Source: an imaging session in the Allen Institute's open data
# Some somatostatin cells prefer one orientation in slow motion and another in fast

Somatostatin (Sst) interneurons are often described as the cortex's averagers: they pool the activity of nearby excitatory cells and return inhibition in proportion. In the upper layers of this mouse's primary visual cortex they were far more particular. A typical responsive cell lost three quarters of its response when a slowly drifting grating turned by 45°, and 67 such cells identified which of eight directions was on the screen in nine trials out of ten.

The surprise is that the preference was not always fixed. Several cells that favoured diagonal stripes drifting slowly favoured vertical stripes drifting fast, and did so in both halves of the hour. The strength of the response was not fixed either. During brief runs on the wheel the response to strong gratings more than tripled, and it took 20 to 30 seconds to subside.

## The circuit and the experiment

From other work, Sst cells are known to inhibit mainly the dendrites of pyramidal cells. Their excitation comes largely from local pyramidal cells, through synapses that strengthen during a train of spikes (Nature Communications, 2023; PMC10630508). They inhibit, and are inhibited by, interneurons that express vasoactive intestinal peptide (VIP). What excites an Sst cell therefore determines when part of the cortex has its dendritic input turned down.

A 16-week-old female mouse, carrying the calcium indicator GCaMP6f in Sst cells, watched gratings for about an hour with no task. She was head-fixed and free to run, but moved only 5% of the time. There were 1,120 trials, 29 of them blank, each two seconds long with one second of grey between. Gratings drifted in eight directions and varied either in contrast (5–80%, at 1 Hz) or in drift rate (1–15 Hz, at 80%). Stripe width was constant, so drift rate also set speed. Both series were shown before and after a six-minute grey screen.

Eight planes, nominally 50 to 280 µm deep and 400 µm across, held about 137 distinct cell bodies, counting only once those that appeared in several planes. Responses are calcium signals with the glow of the surrounding fibres, the neuropil, subtracted. Tuning comes only from trials with the mouse still. "Slow" means 1–2 Hz at 40–80% contrast, and "fast" means 8–15 Hz. In the figures, SD units are multiples of a cell's trial-by-trial standard deviation.

Gratings drove 67 of the 137 cells (49%), with no clear difference between the upper and lower planes. This is probably an underestimate: two thirds of the brighter cells were driven, and about 80% of all cells appear so if little neuropil is subtracted. As expected of Sst cells, they liked strong, slow stimuli. Their responses at 10%, 20% and 40% contrast were 17%, 34% and 72% of the response at full strength, and 53 of the 67 responded best at 1 or 2 Hz.

## 1. The cells are sharply tuned, and a few dozen specify direction

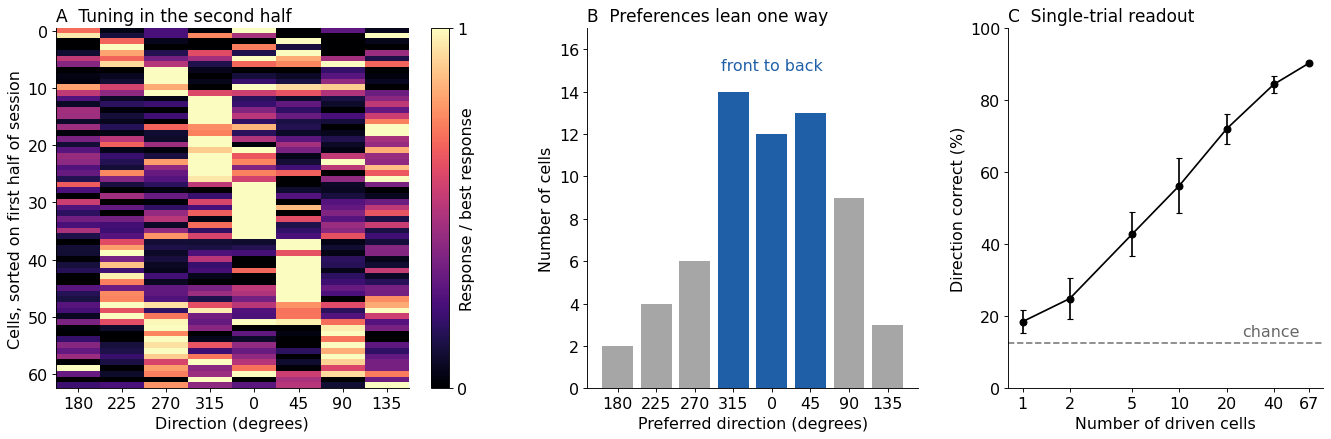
Of the 67 driven cells, 63 distinguished among the directions of slow gratings. On trials not used to choose its preferred direction, the median cell gave 23% of its best response to a grating turned by 45°, and 29% to one turned by 90°. It gave 63% to the same stripes moving the opposite way. The cells thus cared more about the axis of motion than about its sign, although 20 preferred one direction over its opposite by at least two to one. Fifty-three kept the same best axis from the first half of the session to the second (panel A).

Some cells had two axes. In 14 of the 63, stripes at right angles to the preferred ones worked better than either intermediate orientation, giving a four-lobed tuning curve. Chance would produce fewer than two such cells. Eight favoured the two diagonals, and six favoured vertical and horizontal.

This tuning was usable on single trials (panel C). For slow, 80% gratings, a linear readout tested on unseen trials named the direction 43% of the time from five randomly chosen driven cells. It reached 56% with ten, 72% with twenty and 90% with all 67, against a chance level of 12.5%. Of its 29 errors, 21 were exact reversals. Accuracy fell to 53% at 20% contrast and 23% at 10% contrast.

The sharpness was not borrowed from the neuropil, which kept 63% of its best response at 45°. With a much lighter neuropil subtraction the cell bodies kept 35%. Nor did the cells form an evident map: pairs sharing an axis lay 212 µm apart on average, and other pairs 213 µm.

Earlier reports are mixed. A study with similar gratings found only weak selectivity in layer 4 Sst cells (Millman and colleagues, 2020; PMC7591255). A preprint on layer 2/3 describes Sst cells as nearly as well tuned as pyramidal cells, and reports that they are recruited by, and in turn suppress, pyramidal cells of matching orientation (Ogando and colleagues, 2025; PMC12324542). Such selective wiring is the probable explanation here, since an average of randomly chosen neighbours would be nearly untuned. A firing threshold and the indicator's bias towards bursts probably sharpen the curves further.

## 2. Slow front-to-back motion recruits the most cells

Preferences were lopsided (panel B above). They leaned towards 0°, which is taken here to be front-to-back motion, following the Allen Institute's published convention. Thirty-nine cells preferred that direction or one of its two neighbouring diagonals, and only nine preferred the three opposite directions. The imbalance was 40 to 9 in the first half of the session and 41 to 11 in the second. The mean response to front-to-back motion was 2.1 times that to back-to-front motion, and the neuropil showed nearly the same ratio. With fast gratings these two directions were about equally effective.

Front-to-back is how the world slides past a mouse moving forward, but the bias did not need movement. It remained, at 39 to 11, after the mouse had been still for more than 30 seconds.

Millman and colleagues found a front-to-back bias in VIP cells and layer 2/3 pyramidal cells, but only at low contrast, and their deeper Sst cells had varied preferences. One guess is that superficial Sst cells inherit the pyramidal bias and, once contrast is high enough to recruit them, cancel it. A single patch of cortex views only one part of the visual field, however, and the bias may be local.

## 3. Speed changes which orientation some cells prefer

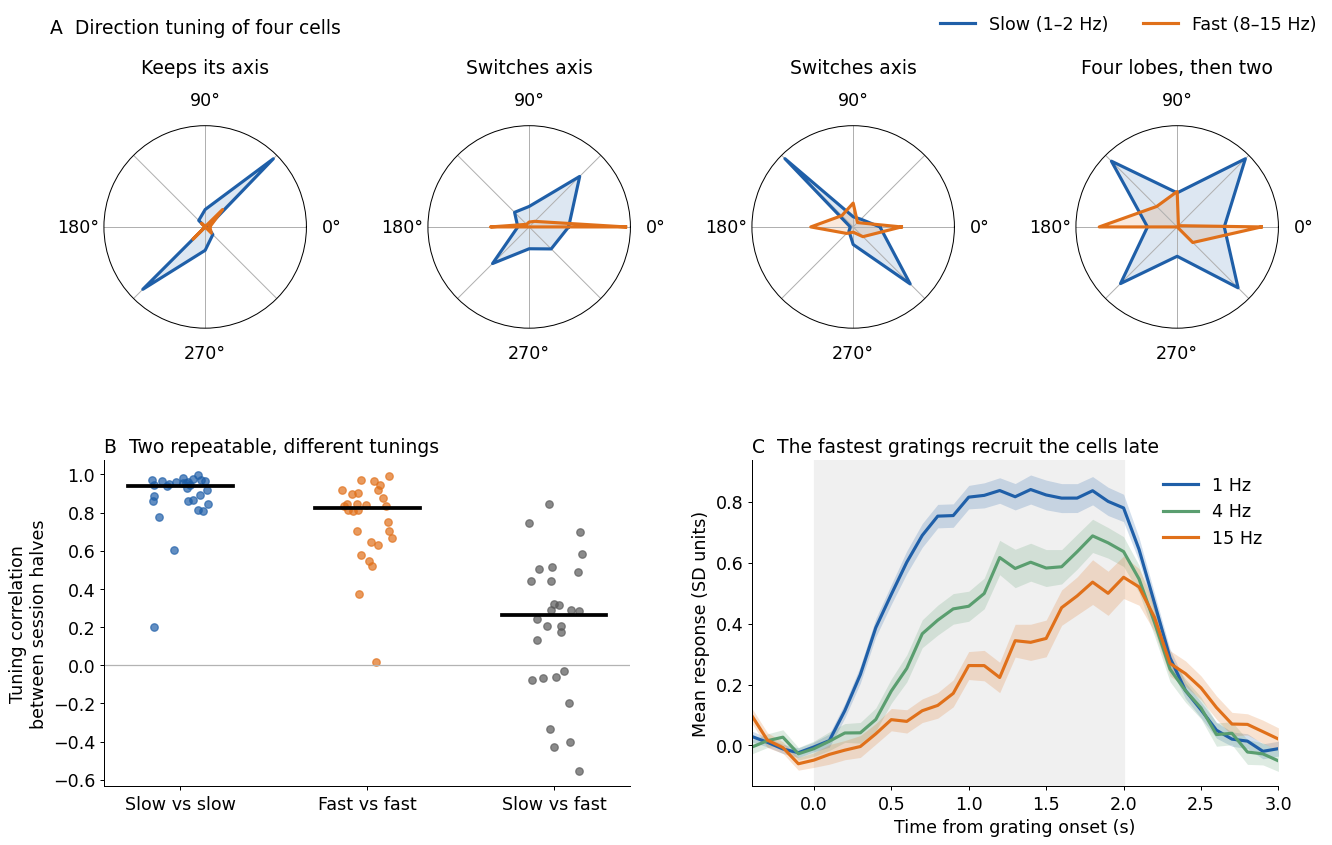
Twenty-eight cells were tuned for direction at both slow and fast speeds. Each tuning was repeatable: the median correlation between the two halves of the session was 0.94 for slow gratings and 0.82 for fast ones. Yet a cell's slow tuning correlated with its fast tuning at only 0.26 (panel B). Halving the contrast did nothing of the kind, leaving a correlation of 0.82.

Eighteen of these cells had a best axis that repeated across the halves at each speed. Nine kept one axis throughout, and nine switched. Eight of the nine switched to the same thing, vertical stripes moving horizontally (0° and 180° in panel A). Their slow preferences had been varied, covering both diagonals and vertical motion. The fast response was often the weaker, but in some cells it was about as large as the slow one, and the previously best diagonal had become almost ineffective. Horizontal motion was not a universal choice, being the best fast axis for only about four in ten of the cells tuned at both speeds.

The population's code changed accordingly. A readout trained on slow gratings named the direction of fast ones on 22% of trials, whereas one trained on fast gratings managed 57%. Part of that gap may reflect the weaker fast responses.

Two overlapping cells mistaken for one could mimic a switch. That is made less likely by four of the nine, which were also visible in a neighbouring plane and switched the same way there. The result also survived the lighter neuropil subtraction. The neuropil itself favoured horizontal motion at high speed, more weakly in absolute size, so the shift extends beyond these few cell bodies.

Orientation tuning in mouse visual cortex is known to depend on stripe width (eNeuro, 2016; PMC5039332). For the dependence on speed seen here, a plausible guess is that a switching Sst cell listens to two groups of pyramidal cells. The slow group differs from cell to cell, while the fast group mostly prefers horizontal motion. Pooling a few distinct groups could also explain the four-lobed curves. Alternatively, the switch may already be present in the inputs, or arise from how the display or the eyes handle fast stripes. Neither pyramidal activity nor eye position was available to decide.

## 4. The response to the fastest gratings builds slowly

Speed also changed timing (panel C above). At 1 Hz the population reached half its peak in 0.43 seconds and then levelled off. From 2 to 8 Hz it took 0.6–0.7 seconds. At 15 Hz it took 1.24 seconds (95% interval 0.9–1.5), or 0.9 seconds with the lighter neuropil subtraction, and was still climbing late in the stimulus.

Weak drive alone does not explain this ramp. A 1 Hz grating at 20% contrast evoked about the same average response as the 15 Hz grating, a third of maximum, and for the first second the two responses were nearly alike. The response to the faint grating reached half its peak in 0.56 seconds and soon levelled off, whereas the 15 Hz response went on to about twice that level. Five cells responded significantly more to fast gratings than to slow ones, against 44 with the opposite preference. Even these five needed 0.9–1.4 seconds to reach half their peak at 15 Hz. Three of them lay in the shallowest plane, although speed preference showed no overall trend with depth.

Synapses that strengthen with repeated use could turn a steady input into such a ramp, as could a slowly fading inhibition of the Sst cells. Both are guesses. If calcium tracks their output, these cells supply relatively little inhibition during the first half second of very fast motion.

## 5. Running amplifies the response to strong gratings

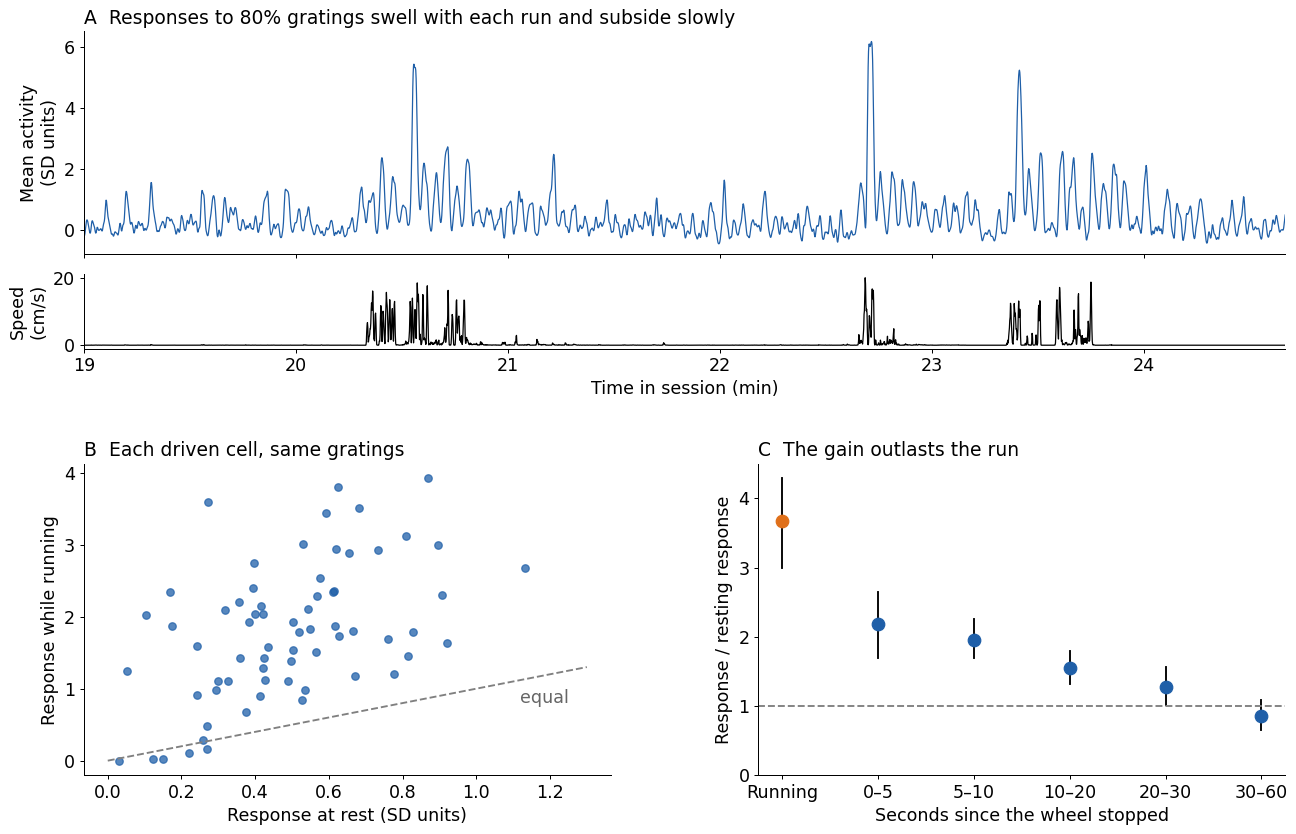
The mouse's running was brief and halting, with a median of 4 cm/s on running trials, but its effect was large. On 43 trials with strong gratings, 40 of them at 80% contrast, spread over 15 episodes of movement, the driven cells responded 3.7 times as much as they did to the same gratings at rest (95% interval about 3.0–4.3). Rest here means more than 30 seconds since the last movement. Sliding the running record against the trials never produced a ratio above 2.1. The gain was 4.2 in the first half of the session and 2.5 in the second, while resting responses held steady. The gain in spikes may be smaller than this gain in calcium.

Individual cells agreed in sign and differed in degree (panel B). Fifty-eight of the 67 increased significantly, and none decreased significantly. The middle half had gains between 2.2 and 4.9. Responses grew 3.0-fold in the preferred direction and 3.8-fold along other axes, so tuning broadened slightly if at all. The direction readout was no better during running: it was right on 24 of 28 trials (86%), against 88% when still.

Running did almost nothing without a strong stimulus. On 16 running trials with faint or absent gratings, the added activity was 3% of that added during strong ones. A ten-second run during the long grey screen also left the driven population unchanged. This argues against brain movement as the cause. Nor was every response multiplied alike: gratings of 10% and 20% contrast drove the cells at rest, yet their gain was only about 1.2, on eight and five running trials. The cells thus reported running mainly when they were strongly driven. With 80% gratings, one cell ranked a running trial above a resting trial 67% of the time, ten cells 86% and all the driven cells 91%. With faint or absent gratings, all of them together reached 59%, where 50% is chance.

This agrees with the finding that locomotion raises Sst activity during visual stimulation but has little effect in darkness (Pakan and colleagues, 2016; PMC5030095). It does not fit the simplest scheme, in which running excites VIP cells and so silences Sst cells. More probably, Sst cells receive amplified visual drive from pyramidal cells, and may themselves become more excitable.

## 6. The gain outlasts the movement by about twenty seconds

The cells did not return to their resting state when the wheel stopped (panel C above). Responses were 2.2 times the resting level in the first five seconds, 2.0 times at 5–10 seconds and 1.55 times at 10–20 seconds. By 20–30 seconds the ratio, 1.3, was no longer clearly above rest, and after that the excess was gone. At 5–10 seconds it was present after nearly every episode of movement.

Lingering calcium cannot account for this, because the signal fell back within a second of each grating. Nor was the mouse simply about to run again, since the excess remained when no movement followed for ten seconds. Responses also rose a little ahead of movement. On 19 trials in the five seconds before the wheel turned, after at least ten seconds of stillness, they were 1.3 times the resting level (95% interval 1.1–1.6).

A gain that seems to start before movement and fades long after it probably reflects arousal, carried by modulators such as acetylcholine or noradrenaline. That is an inference, as neither pupil size nor movements of the face were available. What the session shows is that, with the wheel still, the same grating can evoke twice the Sst response depending on what the mouse did five to ten seconds earlier.

## 7. The previous grating may leave an orientation-specific trace

The population's response to a slow grating was 23% smaller (95% interval 9–37%) when the previous strong grating had shared its axis than when it had not. A loss appeared whether the earlier stripes had moved in the same direction or the opposite one. It was not concentrated in the cells that had just responded most: those preferring the repeated axis lost 15%, and the others 31%.

There was no sign of general fatigue. A strong grating that followed another strong grating evoked a response 13% larger than one that followed a faint grating, a difference within noise. One guess is that orientation-selective pyramidal inputs, or their synapses, adapt and do not recover in the one-second gap. This is the least secure finding. It rests on 60 repeats, and was clear in the second half of the session (33%) but not in the first (9%). A matching grating three trials back went with a similar loss, while one two trials back did not, so chance may contribute.

## 8. A few cells do the opposite

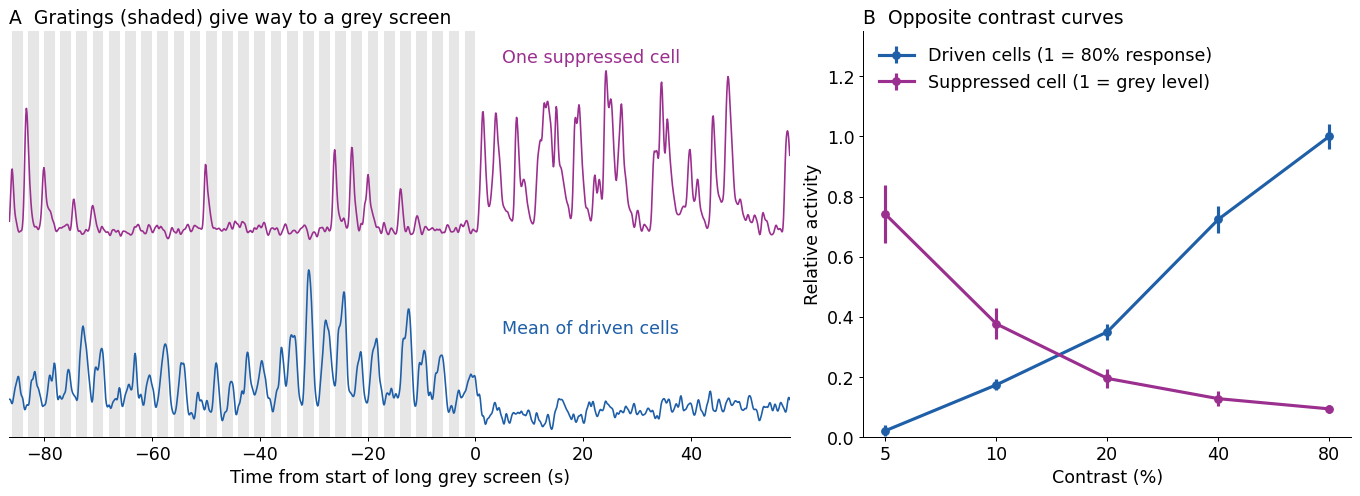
Three of the 137 cells were active on a grey screen and suppressed by gratings, with either full or light neuropil subtraction. In two bright cells, strong gratings removed three quarters or more of the grey-screen activity. The other was only sparsely active, and its suppression is less certain. Two of the three lay in the shallowest plane.

The clearest, shown in the figure, lay at about 140 µm. It lost more than 60% of its activity at only 10% contrast and about 90% at full strength, and strong gratings suppressed it in all eight directions. When the gratings ended and the driven population fell quiet, it began producing large calcium transients within about two seconds. These came in bouts through the six minutes of grey, with long quiet stretches between.

This behaviour resembles that reported for VIP cells and for another interneuron class, the Sncg cells (Millman and colleagues; Nature, 2022, PMC9279161). Pooled inhibition from the driven Sst cells could supply such untuned suppression. The three may be an unusual Sst type or cells of another class. This mouse line is known to label some other interneurons, although the ones reported are fast-spiking cells (Frontiers in Neural Circuits, 2013; PMC3857604). The molecular identity of the three is unknown.

## What this suggests about the circuit

In this one session, the visual stimulus determined which Sst cells responded, through orientation and speed together. The animal's state scaled their response to strong gratings, over a nearly fourfold range and with a memory of about twenty seconds. If their outputs are as selective as their responses, the upper cortex receives several parallel streams of dendritic inhibition, which are weakened and partly regrouped when motion becomes fast, and turned up together when the mouse stirs. The recording measured the cells' calcium and not their effect on targets, so that last step remains a hypothesis.

